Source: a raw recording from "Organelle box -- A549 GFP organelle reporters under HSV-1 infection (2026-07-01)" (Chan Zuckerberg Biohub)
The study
Live A549 human lung adenocarcinoma cells, each well carrying one GFP-tagged organelle marker, were left uninfected or given mCherry-tagged herpes simplex virus 1 (HSV-1) at MOI 3 and imaged on a spinning-disk confocal every 3 h.

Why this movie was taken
It is one of 16 fields from infected well B4 with GFP-tagged ACTB (actin cytoskeleton marker); 9 uninfected fields come from well A4. It was not chosen for what it shows. Four panels show one field: top left, ACTB-GFP, maximum projection; top right, label-free phase, one plane; bottom left, the virus's mCherry, which fills infected cells, one plane; bottom right, Hoechst (DNA), one plane. There are 7 frames, at 0, 3, 6, 9, 12, 15 and 18 h after virus was added; 0.351 µm per pixel. Cells can move, divide or detach unseen between frames. The projection may not span the full cell depth, and single planes can miss structures. Fluorescence is shown at gamma 0.7 with fixed contrast, and bright parts can saturate. Bleaching, drift and focus are uncorrected. Fields of one well may overlap and are not independent replicates.

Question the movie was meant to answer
What, if anything, changes in the actin reporter, cell shape, viral mCherry signal and nuclei over 18 h after virus is added, and when?

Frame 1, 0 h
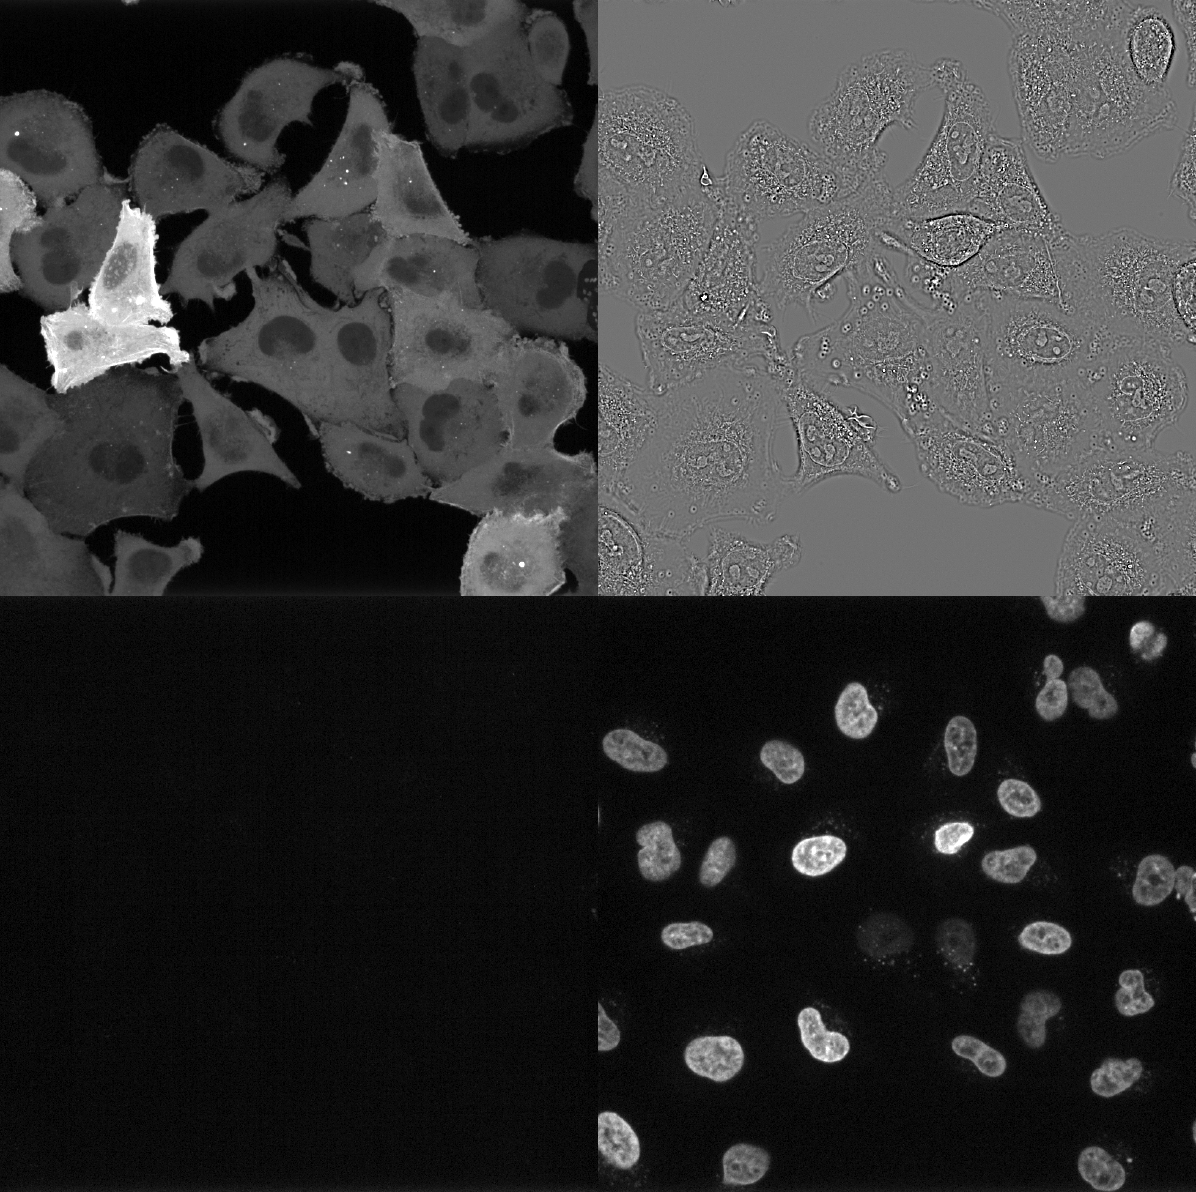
These A549 lung epithelial cells are still in their uninfected-looking state: spread, attached to one another in loose islands, and making no detectable viral mCherry. Their shape depends on actin cycling between soluble monomers and filaments, which support the cortex, push out the edges and pull on adhesions. ACTB-GFP reports both pools. Most cells show a diffuse cytoplasmic haze, probably largely monomer, with brighter ruffled or spiky margins where filaments concentrate, and nuclei that exclude much of the reporter. A few cells express far more of it, so each cell is best compared with itself over time.

The nuclei are in interphase, with textured Hoechst staining and nucleoli visible in phase. Several are lobed or paired. One broad central area holds two faint nuclei with no clear border between them: either a binucleate cell or, as likely, two flat, tightly apposed neighbours. Uninfected fields also contain such faint nuclei, so weak dye labelling is ordinary variation here.

HSV-1 is known to fuse with host membranes, send its capsid along microtubules to the nucleus and express genes in waves while replicating its DNA there. At MOI 3, roughly 95% of cells should receive infectious virus if the titre holds for A549. The dark mCherry channel therefore means the reporter has not accumulated; it cannot show whether particles have entered. The experiment now asks whether adhesion, actin and nuclear organization change as viral expression rises.

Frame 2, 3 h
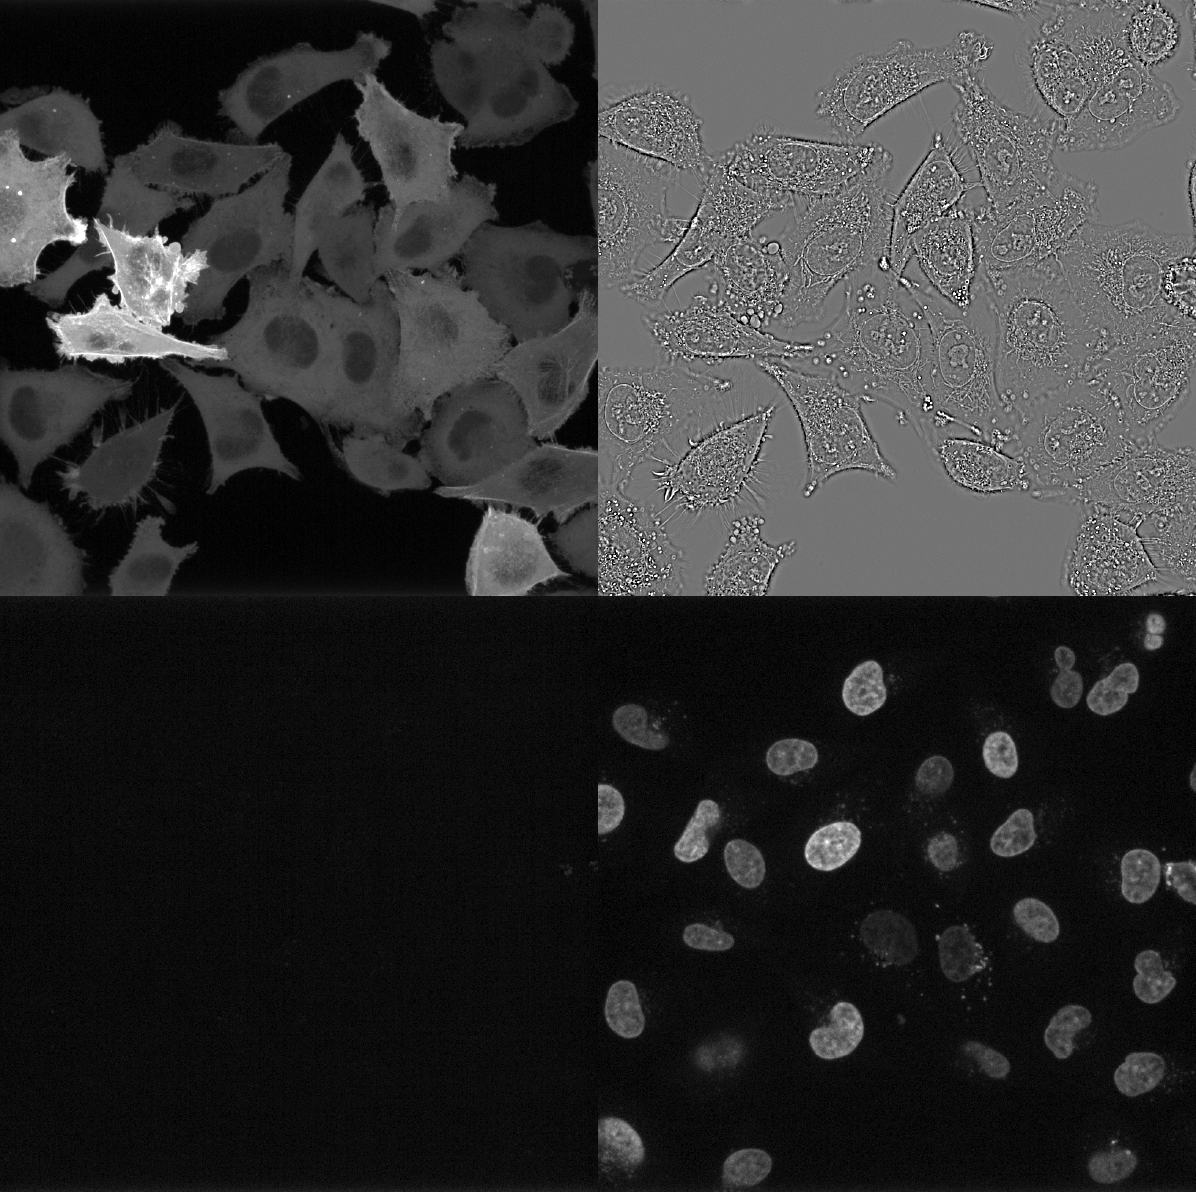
Several cells have pulled in their margins and loosened from neighbours, while others remain spread. The broad cell beside the two strong reporter expressers changes most: it contracts to a narrow teardrop whose edge bristles with thin actin-containing processes. These are probably retraction fibres, membrane still held at old adhesions as the body withdraws. Its nucleus blurs in Hoechst and its nuclear shadow disappears from the actin projection, consistent with a thicker cell lifting the nucleus from the focal plane. One strong expresser extends a narrow tail; the other is now folded and ruffled, with brighter actin-rich structures.

Viral mCherry still fills no cell, yet this field already departs from uninfected ones. Its cells' footprint slips from about 68% to 64% of the area, whereas uninfected cells spread further over the same 3 h. Ordinary migration or shared handling therefore explains the retraction poorly, and an early response to virus is likelier. In other epithelial cells HSV-1 activates Cdc42 and Rac1, regulators of actin protrusion (PMC10704452), but nothing here reports those GTPases. Most nuclei remain interphase-like. The two faint central nuclei are now sharply outlined but still dim, favouring weak dye labelling over poor focus, and phase shows a line between them, so they probably belong to two neighbours.

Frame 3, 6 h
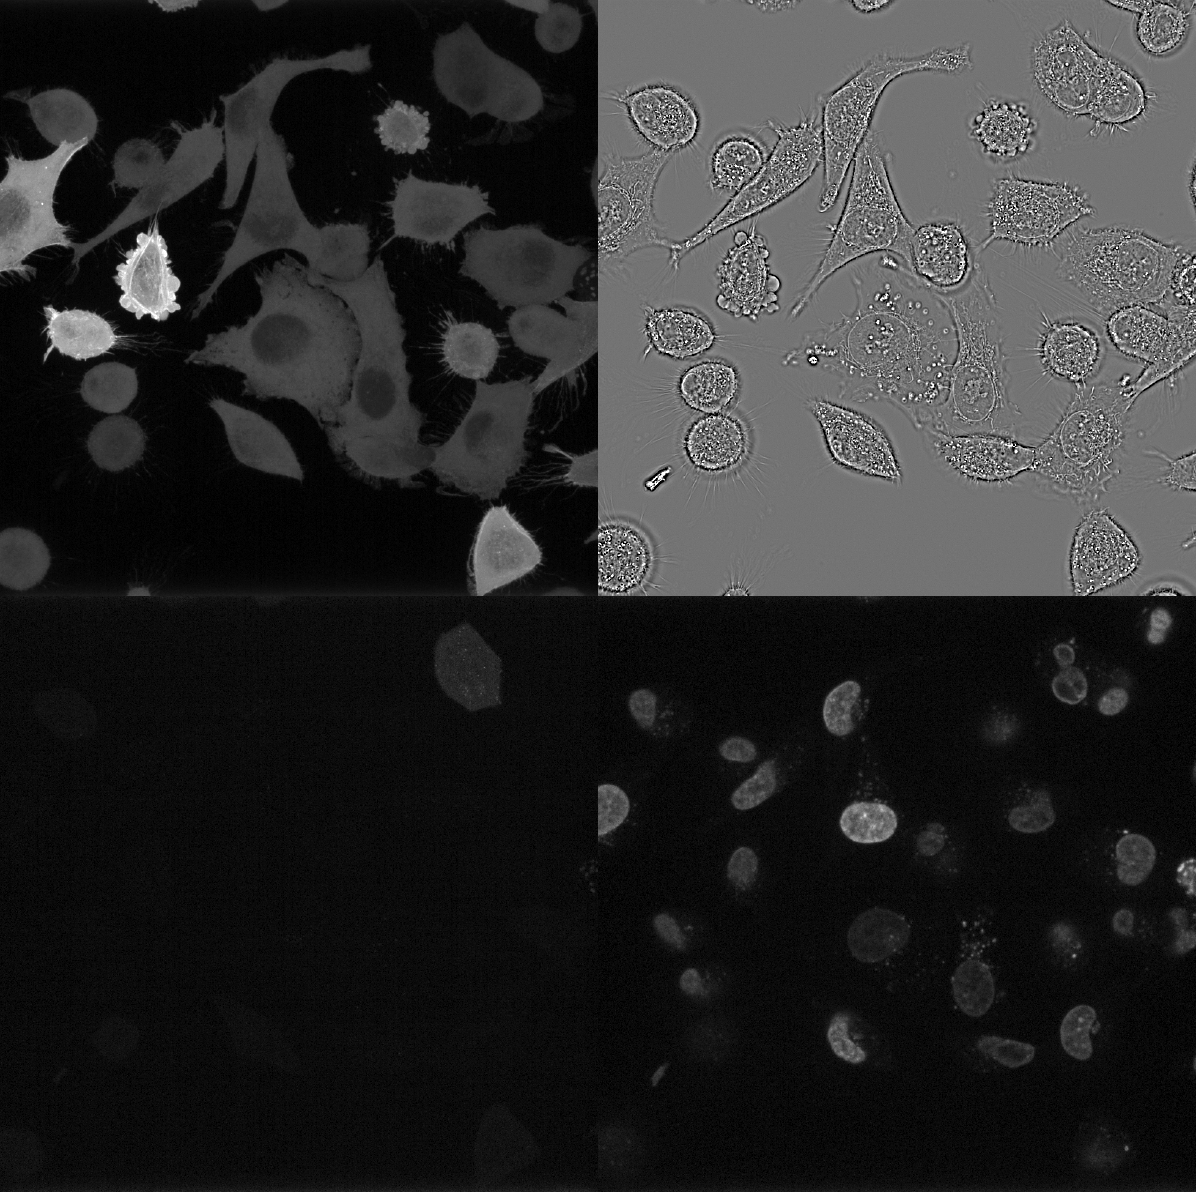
Contraction now spreads through the field: many cells shorten, round up or stretch into spindles, breaking up the islands and shrinking the cells' footprint from about 64% to 38% of the area. Retraction fibres mark former attachments; the tailed strong expresser leaves some where its tail lay. Its folded neighbour bulges into blebs around an ACTB-bright inner rim, as another cell does farther off. Contractile pressure probably pushes membrane off a weakened cortex, while adhesions loosen. The rounded cells show no condensed chromosomes, so mitosis is unlikely.

Viral mCherry first fills one cell clearly and several faintly, showing reporter expression has begun. Many contracted cells remain dark, so shape change outruns detectable reporter. Uninfected fields keep spreading at this hour, so the collapse goes with exposure to virus and probably reflects early viral effects, though which viral step drives it is not reported. Several nuclei fade or blur, partly because rounding lifts them from the plane. A few show rim-weighted Hoechst, including the nucleus of the cell leading in mCherry, possibly early chromatin displacement by viral replication compartments.

The two central neighbours with faint nuclei stay broad and spread, now with a clear border between them, so contraction is not uniform.

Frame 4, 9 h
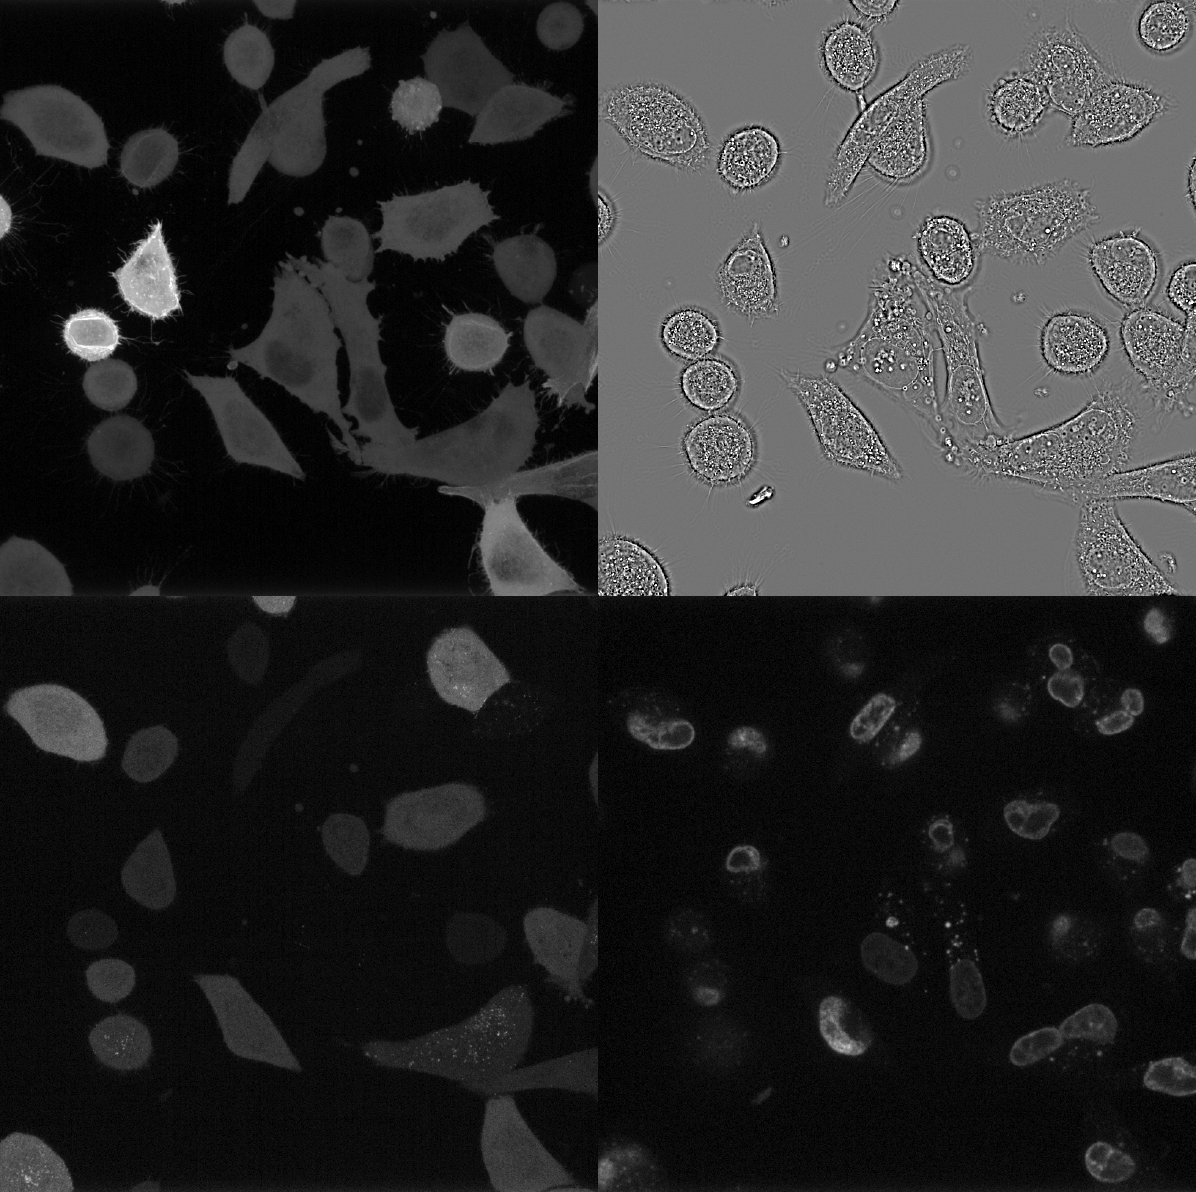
Viral gene expression now takes hold across most of the field: mCherry fills many cells at different levels, and the cell that led at 6 h is among the brightest. Nuclei change alongside it. In many mCherry-positive cells, Hoechst outlines a rim or septa around dark lobes, strengthening the case that growing replication compartments are pushing host chromatin outward, though viral DNA is not labelled separately.

The two broad central neighbours are the useful contrast. They stay dark in mCherry and keep evenly stained nuclei, so they are probably uninfected or delayed, yet they narrow and a gap opens along their border. Retraction therefore does not require detectable reporter.

Contraction is also not one-way. The folded strong expresser loses its blebs and becomes an ACTB-rimmed teardrop with mCherry, so blebbing did not mean death. A formerly round, mCherry-positive cell flattens into a broad oval. The formerly tailed strong expresser rounds up, with straight ACTB-rich bands framing its centre, probably reorganized cortical actin.

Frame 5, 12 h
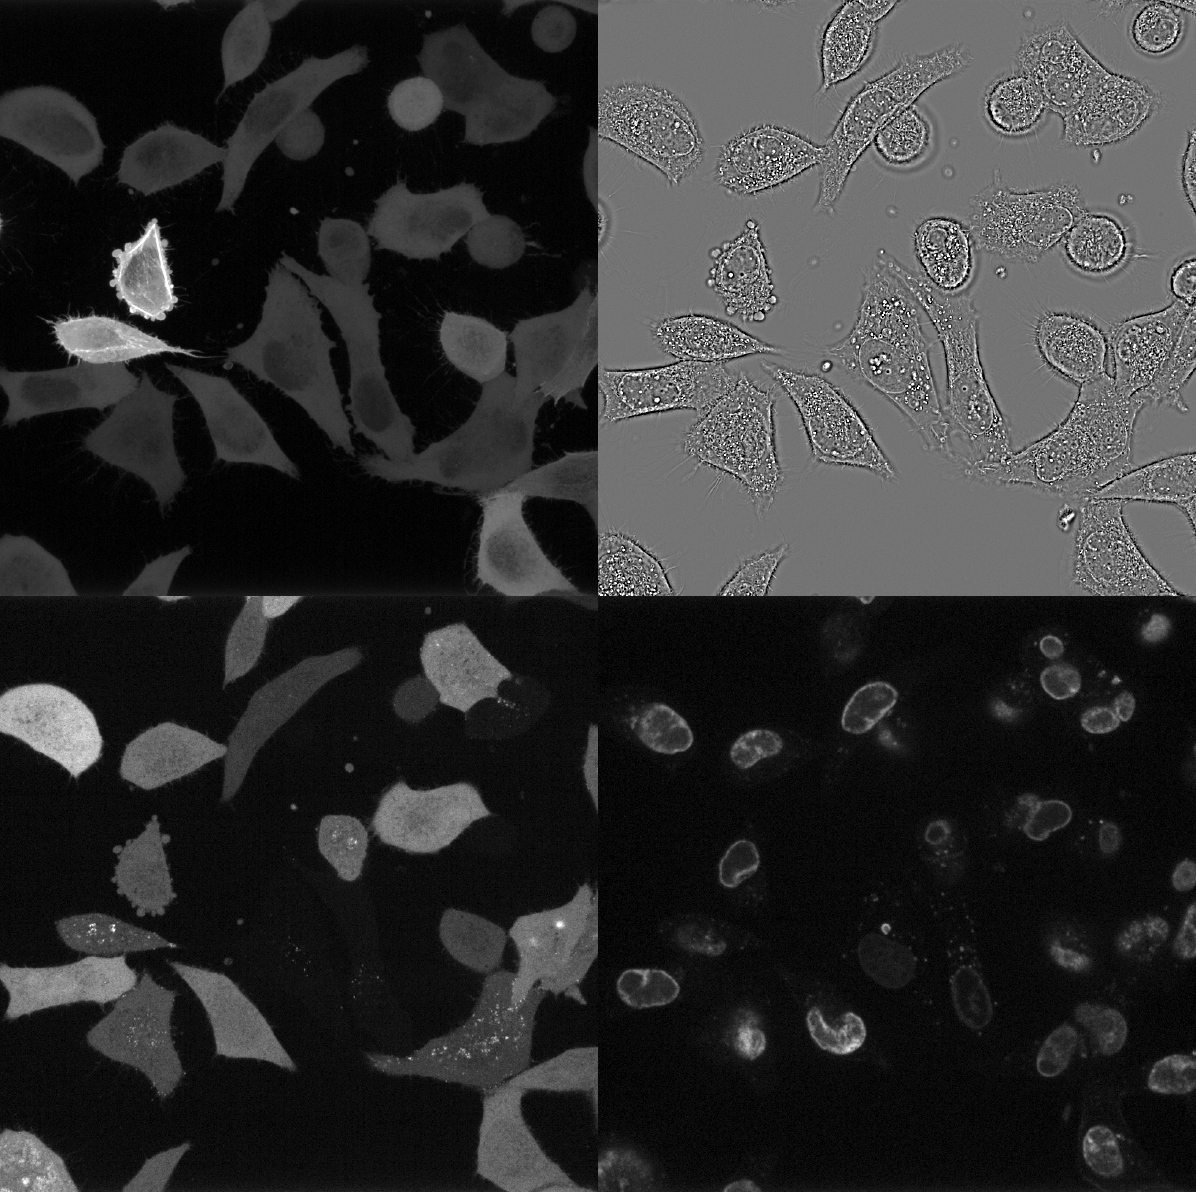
Rounding proves reversible even as infection advances: the column of three rounded cells, including the formerly tailed strong expresser, re-spreads into a spindle and two broad, angular cells, and other rounded cells elongate too. They must have rebuilt adhesions and actin-driven edges, so early contraction was not commitment to death. Meanwhile mCherry rises in most of these cells, showing continued accumulation of viral reporter.

Flattening brings nuclei back into plane, where several show rim-weighted Hoechst around dark lobes. Of the central neighbours, the narrower now shows this pattern with barely detectable mCherry, favouring delayed infection; the broader keeps an even nucleus.

Actin outcomes diverge. The teardrop strong expresser blebs again, with mCherry filling the blebs outside an ACTB-bright rim, consistent with local membrane–cortex detachment. The spiky round cell becomes smooth and diffusely ACTB-labelled, so its surface protrusions have gone. Bright mCherry puncta grow more prominent in some cells, perhaps reporter in lysosomes or aggregates; they cannot be read as virions.

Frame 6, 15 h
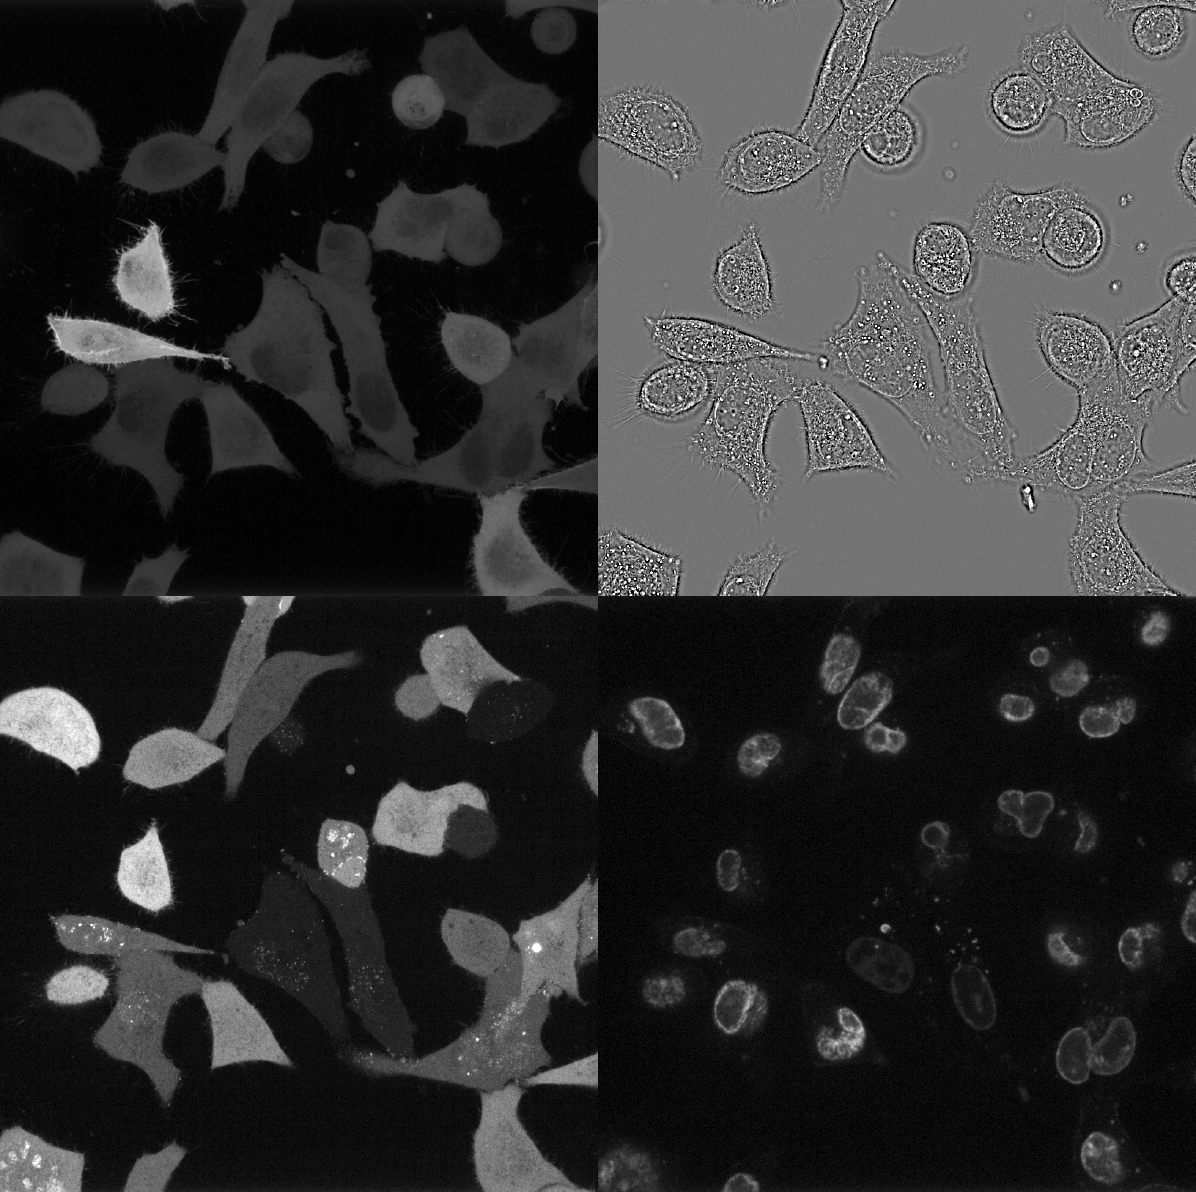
Infection now reaches the late cells. Both central neighbours show weak, diffuse mCherry with perinuclear puncta, and the broader one's Hoechst becomes less even, with faint dark patches inside a rim. This favours delayed infection over the "uninfected" reading. Two other previously dark cells, including the round cell now partly enclosed by its bright neighbour, also begin to fill.

The teardrop strong expresser loses its blebs again as its mCherry rises sharply. Its ACTB-bright rim gives way to a more even signal with fine spikes, so it has probably reattached membrane to cortex and relaxed the dense cortical network. It is still active, not dying.

Shape changes still run both ways: of the two broad cells that had re-spread below the tailed strong expresser, one rounds into an oval trailing retraction fibres, while the tailed strong expresser lengthens. ACTB-GFP dims in several strongly infected cells but little in the central pair or the teardrop cell. Uninfected cells, imaged the same way, dim by only about 2% over these 3 h against about 10% here, so bleaching alone is a poor explanation. Viral host shutoff could contribute, but a peripheral round cell with almost no mCherry dims too, so loss of ACTB-GFP does not simply follow reporter level.

